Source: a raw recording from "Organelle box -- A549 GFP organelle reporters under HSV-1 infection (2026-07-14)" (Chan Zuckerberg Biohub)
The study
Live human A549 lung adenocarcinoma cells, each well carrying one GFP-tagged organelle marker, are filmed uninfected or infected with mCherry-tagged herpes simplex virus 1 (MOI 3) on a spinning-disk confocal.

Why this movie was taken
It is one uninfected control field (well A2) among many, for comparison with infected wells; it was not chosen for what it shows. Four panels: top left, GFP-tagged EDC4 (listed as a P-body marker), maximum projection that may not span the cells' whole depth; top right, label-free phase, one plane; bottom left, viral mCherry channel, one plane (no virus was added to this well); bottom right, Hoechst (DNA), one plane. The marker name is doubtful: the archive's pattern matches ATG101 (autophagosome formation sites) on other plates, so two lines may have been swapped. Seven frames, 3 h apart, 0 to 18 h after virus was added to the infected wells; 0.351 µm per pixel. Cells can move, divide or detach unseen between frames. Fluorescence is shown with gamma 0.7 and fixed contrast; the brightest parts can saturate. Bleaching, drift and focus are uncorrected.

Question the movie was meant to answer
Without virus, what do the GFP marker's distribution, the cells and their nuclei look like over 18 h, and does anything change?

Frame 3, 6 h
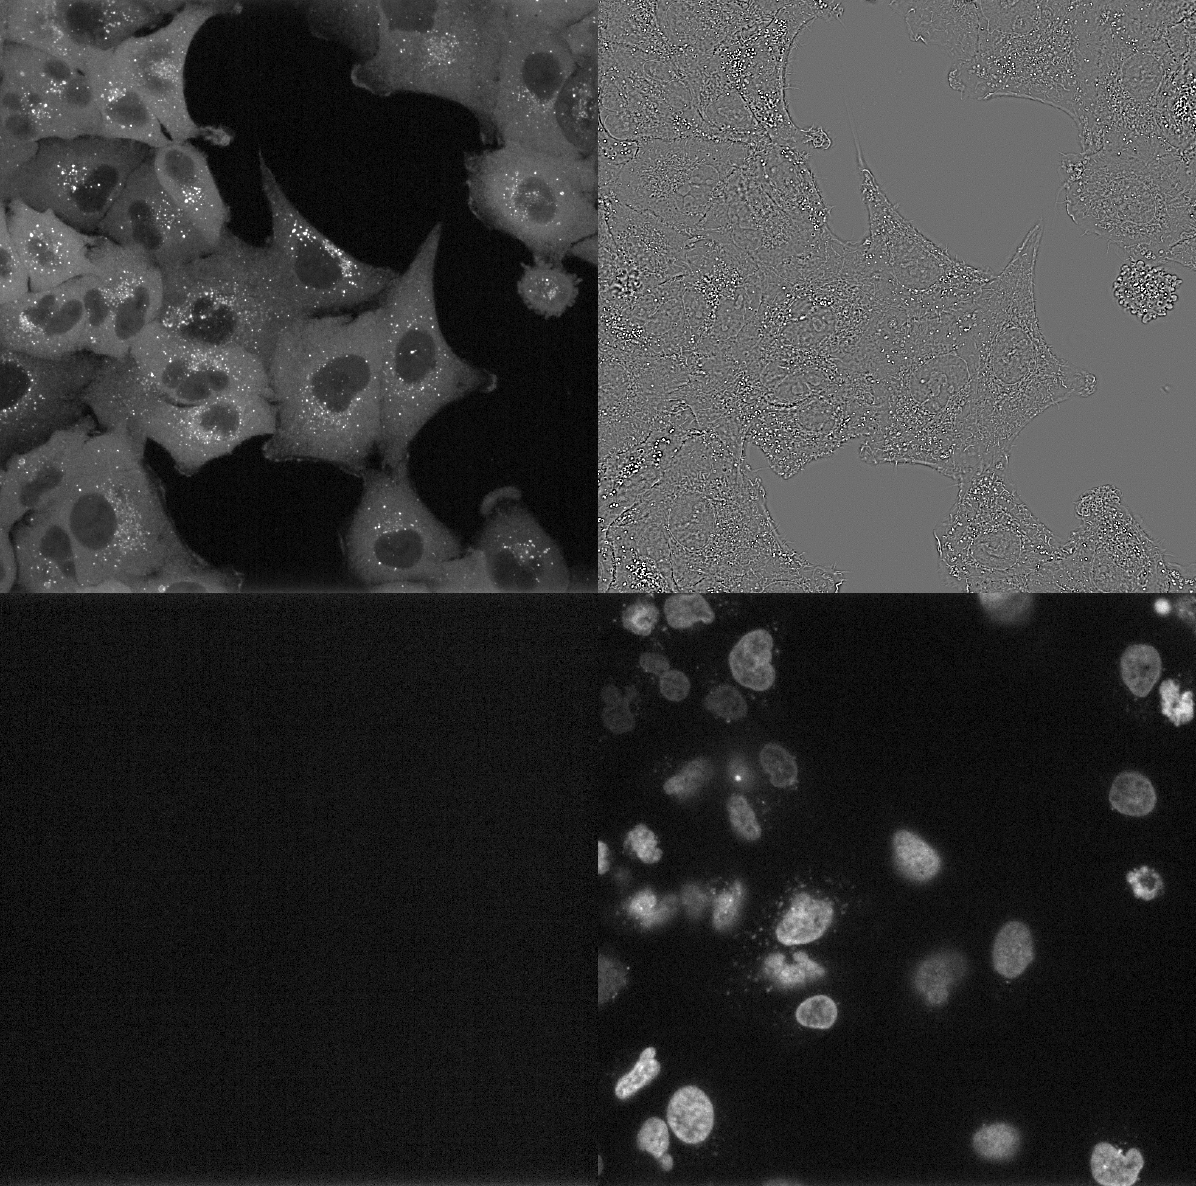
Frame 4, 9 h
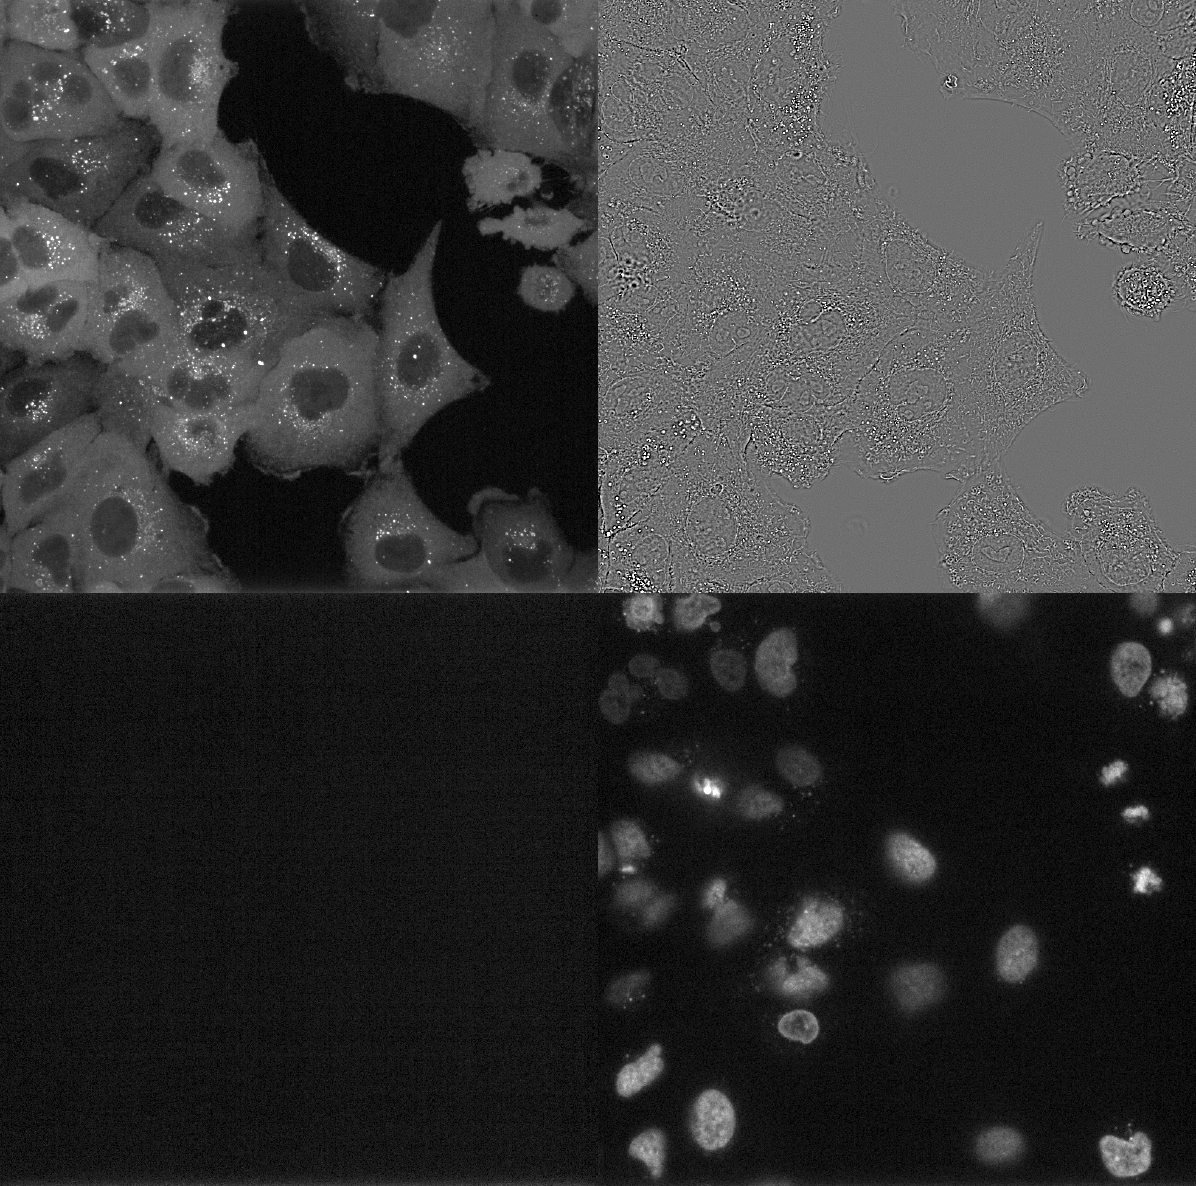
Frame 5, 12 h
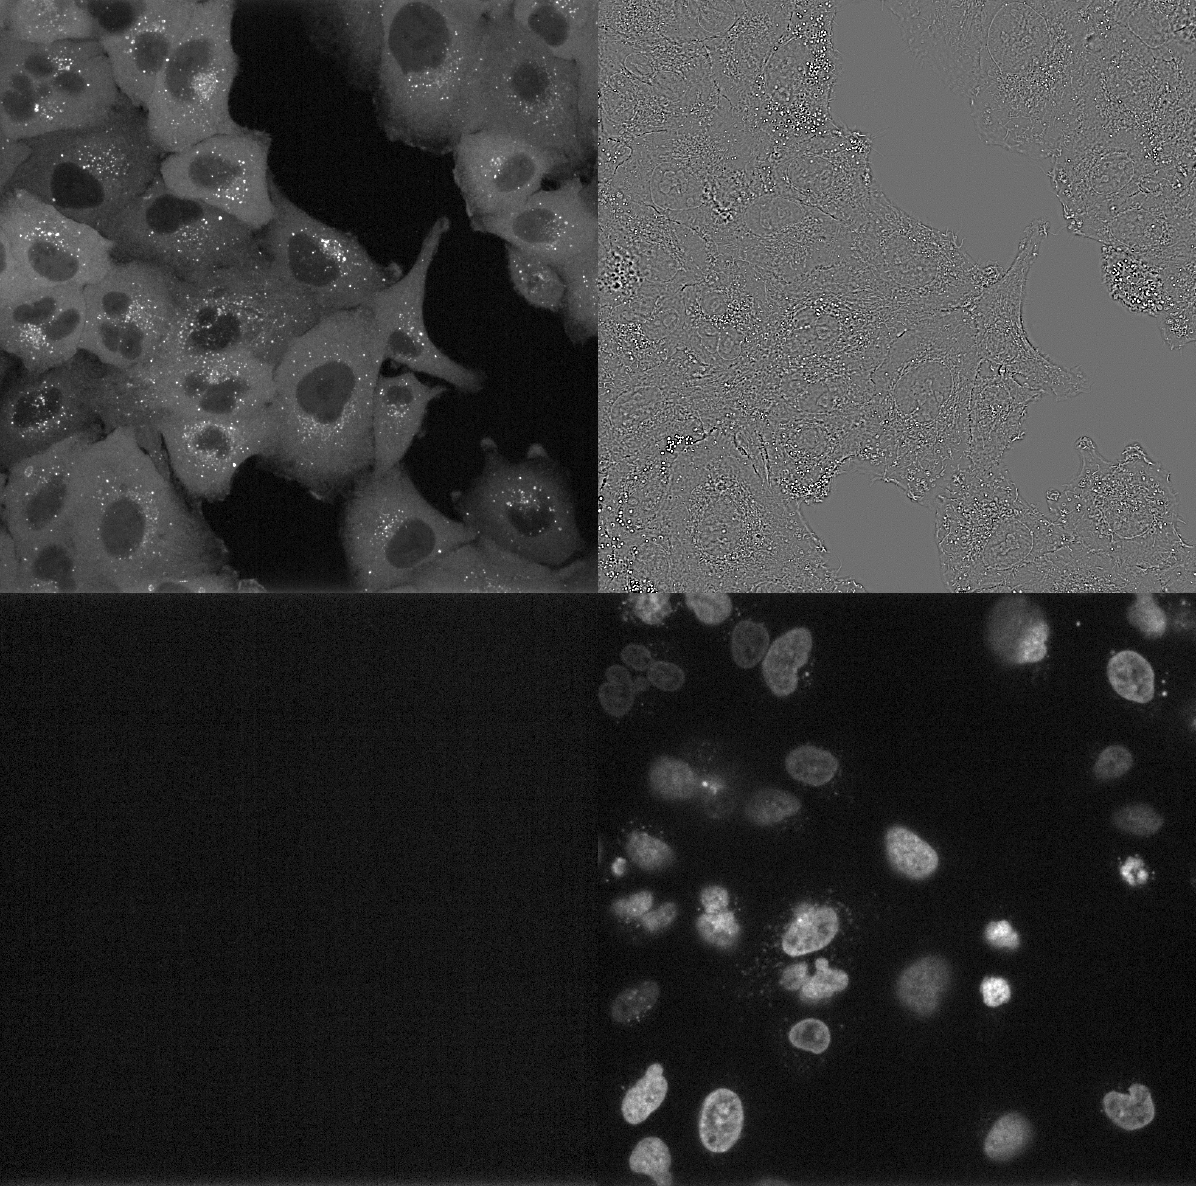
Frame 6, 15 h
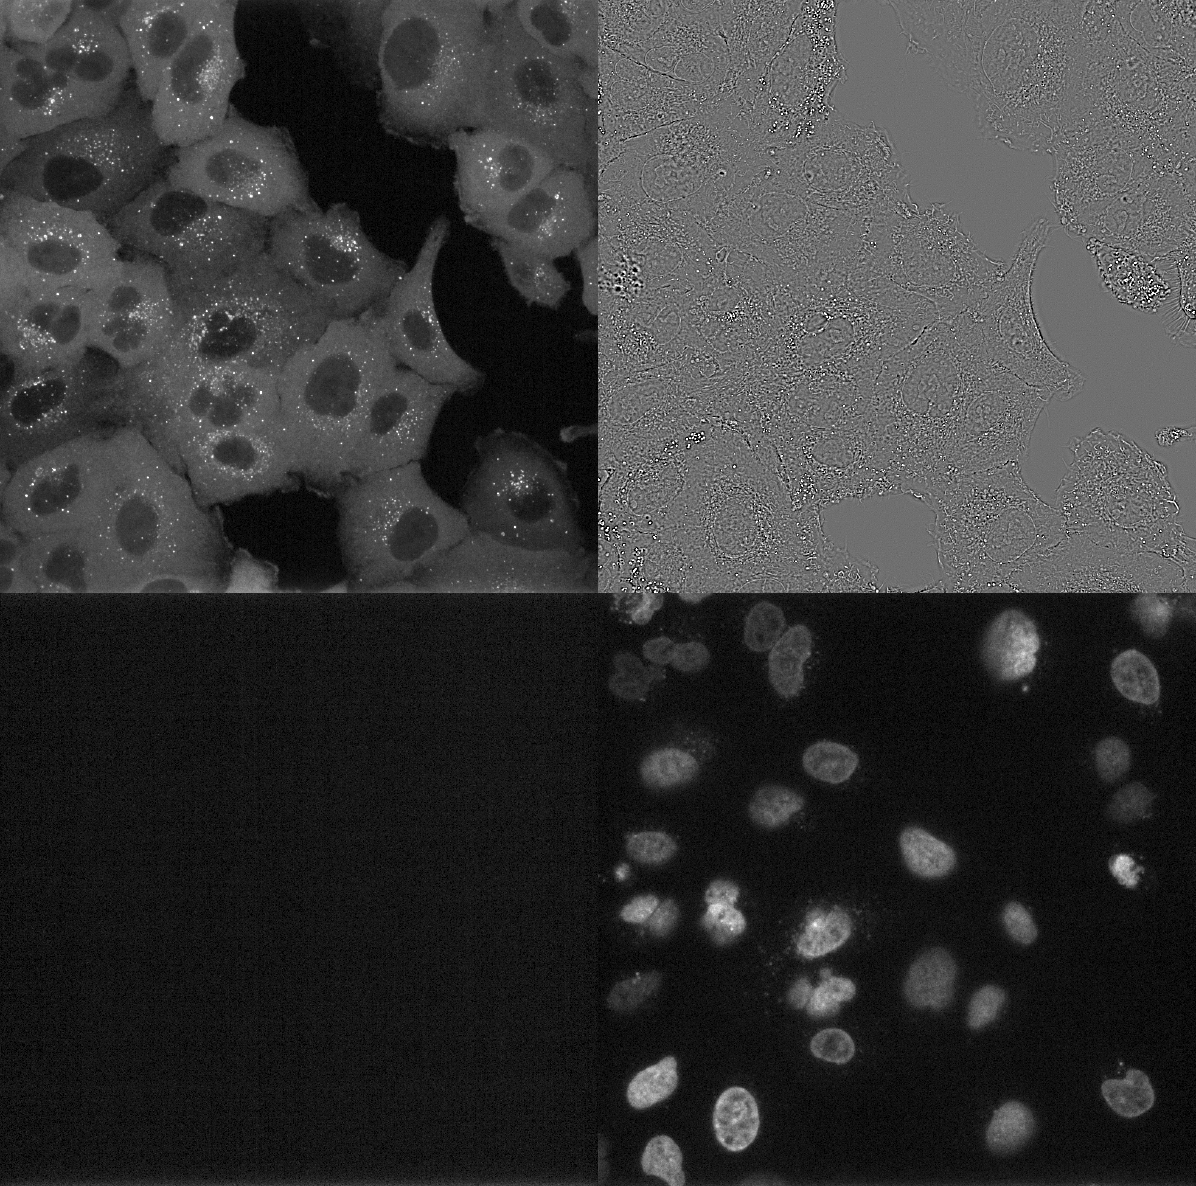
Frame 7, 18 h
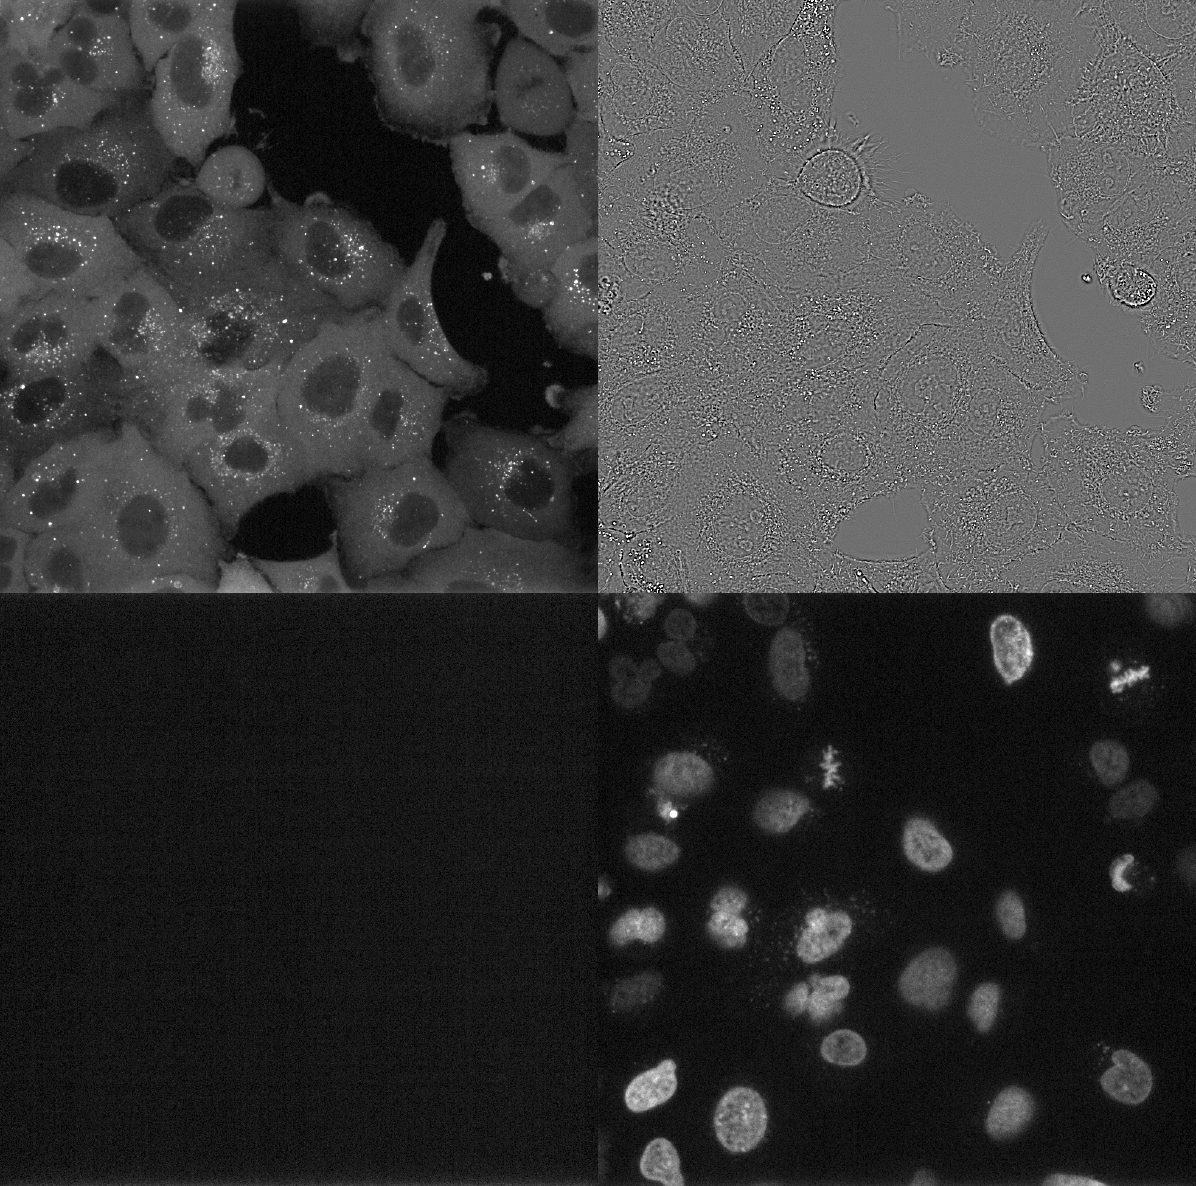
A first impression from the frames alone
Clear marker puncta drop sharply through mitosis, but a faint, small subset survives to metaphase. Seen: clear puncta went from about 29 in the mother at 6 h to three or four per daughter at 9 h, then returned to 11 and 18 by 12 h. In the two metaphase cells at 18 h they fell from 26 to 10 and from 24 to one, and faint puncta persist in both. Known: P-bodies disperse in mitotic U2OS cells (PMC3534667); reports on mitotic autophagy conflict (PMC7138195, PMC7282624). Inference: there may be two punctum classes, one dissolved by mitotic kinases and one resistant, such as lysosomes, autofluorescent bodies or a second condensate. The two metaphase cells differ (10 against one), which could reflect stage. Rounding and incomplete projection depth may hide puncta.

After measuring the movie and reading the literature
Bright marker dots mostly fade during cell division
In five of six uninfected lung cancer cells seen before and during metaphase, most of the bright signal from dots of a tagged protein disappeared from the image, but the sixth kept about half, and the images may not cover the full height of a rounded dividing cell.

In uninfected A549 cells the GFP marker forms tens of small bright dots, mostly near the nucleus, over a diffuse cytoplasmic pool. The first reader noticed that they become scarce in dividing cells. In the projected images this is right. In the main movie a mother with 29 dots at 6 h gives late-mitotic daughters with 8 and 5 at 9 h, and 12 and 13, with bright ones again, at 12 h. Two cells in metaphase at 18 h go from 21 to 12 and from 26 to 2.

Across four control fields in two wells, six metaphase cells have an earlier frame. Five fall to 0.06-0.33 of their summed dot signal and one to 0.54. Equal discs keep four of these drops at every radius; the main rounded cell varies (0.93, 0.29, 0.40) and the sixth hardly drops. A prometaphase cell keeps 0.70, and a metaphase cell without an earlier frame has 29 dots. Loss is common but incomplete.

It is not general drift: interphase cells keep a median 0.96 over 3 h, and four of five automatically linked metaphase cells lie below the first percentile of 234 pairs. It is not poor contrast: added dots are recovered about as well or better in metaphase.

The projection could have produced part of it. The DNA plate remains a dark gap in most metaphase projections, the diffuse signal falls rather than rises, and some dots look slightly wider. These fit missing depth in a tall cell. Metaphase cells that keep many dots argue that depth is not the whole answer, but only full stacks can decide. A rounded knobbly cell that I first used as a non-mitotic control has condensed DNA of unclear state and is withdrawn.

The interpretation is half supported. Mitotic dispersal is established for either candidate: Hedls (EDC4)-labelled P-bodies disappear in mitotic U2OS cells, and ATG13 and WIPI2 puncta, in ATG101's pathway, are repressed in mitosis, while ULK1 and ATG13 are diffuse in mitotic HeLa. Two punctum classes are not shown: the remainder varies from 2 to 29 and is dimmer in most cells, as a gradual fade would give. Whether the same dots persist, which kinases act, and whether the remainder is autofluorescence are untested.

What is left as possibly new is only the variable remainder, in a line of doubtful identity. I saw no mitosis in two infected fields, so infection was not tested. The practical use is modest: mitotic cells should be set aside when dots are counted in these control wells (inference).

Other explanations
1. Incomplete projection depth or optical dimming of tall rounded cells: about 25% as main cause, and likely to contribute. For: in the GFP projection the DNA plate stays a dark gap (GFP over DNA 0.66-0.81 of cytoplasm in 6 of 7 complete metaphase outlines, 0.95 in the seventh), as it would if cytoplasm above and below were not projected, though an upright plate can also do this; diffuse GFP falls; fitted spot width rises slightly, e.g. 0.67 to 0.77 and 0.58 to 0.80 px, and is unchanged (within 0.01) in 3 of 6. Against: two metaphase cells with many bright puncta in the same kind of projection, and infected rounded cells whose brightest spots reach 155-202. The infected cells are a poor match (virus, no before-frame). I withdraw the knobbly cell as a non-mitotic control: its DNA is condensed and ring- or plate-like at 0-9 h, so its state is unclear, and its own puncta fall from 24 to 11.
2. Brighter background hiding spots: under 3%. Added spots are found as well in paired metaphase cells as in their earlier frames at all but one setting: wide spots 81-93/98-100/99-100% where run with main telophase 87-88/95-99/100%; narrow spots 82-98/92-100/98-100%. A_2_5 at amplitude 80 is 92 against 93%. This tests contrast, not depth.
3. Bleaching or general drift: under 2% (interphase median 0.96; daughters recover).
4. Two punctum classes, one mitosis-resistant: about 8%. For: a remainder exists. Against: it ranges from 2 to 29 spots and is dimmer in most cells, as a fading tail would be. Neither persistence of the same dots nor class can be tested at 3 h.
5. Remainder is lysosomal or autofluorescent: about 10%. No consistent excess over Hoechst or mCherry spots, but single planes and no working positive control make that null uninformative.

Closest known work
PMC3534667 (opened): nearest, if the marker is EDC4. In U2OS, Hedls (EDC4)-labelled P-bodies number 7±3 in S/G2 and were not detectable in mitosis (10 mitotic cells); live GFP-Dcp1a shows most vanishing at or before envelope breakdown, occasionally minutes after, and returning after nuclear envelope assembly. Same: loss and return. Differs: A549, more and smaller puncta, and a variable remainder at metaphase.
PMC7138195 (opened): nearest if ATG101. ATG13/WIPI2 initiation puncta repressed in unperturbed mitosis, restored after; ATG101 puncta not described. Its primary paper PMC6964153 could not be opened.
PMC7282624 (opened): ULK1 and ATG13 diffuse in mitotic HeLa, yet argues for active mitotic autophagy; ATG101 has no mitotic band shift.
PMC5129964 (opened): LC3 puncta reduced, flux active in early mitosis.
PMC7282621 (opened): primer on ULK-complex phosphorylation in mitosis.
Left as possibly new: only the variable metaphase remainder in this line.

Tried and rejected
Candidate condensed nuclei were gathered from all six opened movies; edge and overlapping mitotic cells (an anaphase in B_2_3, a plate at the edge of A_2_5) were not outlined. The edge metaphase in B_2_3 at 15 h has 3 puncta but no before-frame. Tests: spot injection, interphase null, negative peaks and spot width, equal discs and plate visibility, Hoechst/mCherry coincidence (uninformative).
Corrected on review: the knobbly cell is no longer called a non-mitotic control; 'five of six' auto-linked transitions became four of five metaphase cells; negative peaks were not zero in every mitotic outline; depth loss was given more weight. Not run: full stacks, faster imaging, genotyping, untagged cells, inhibitors.

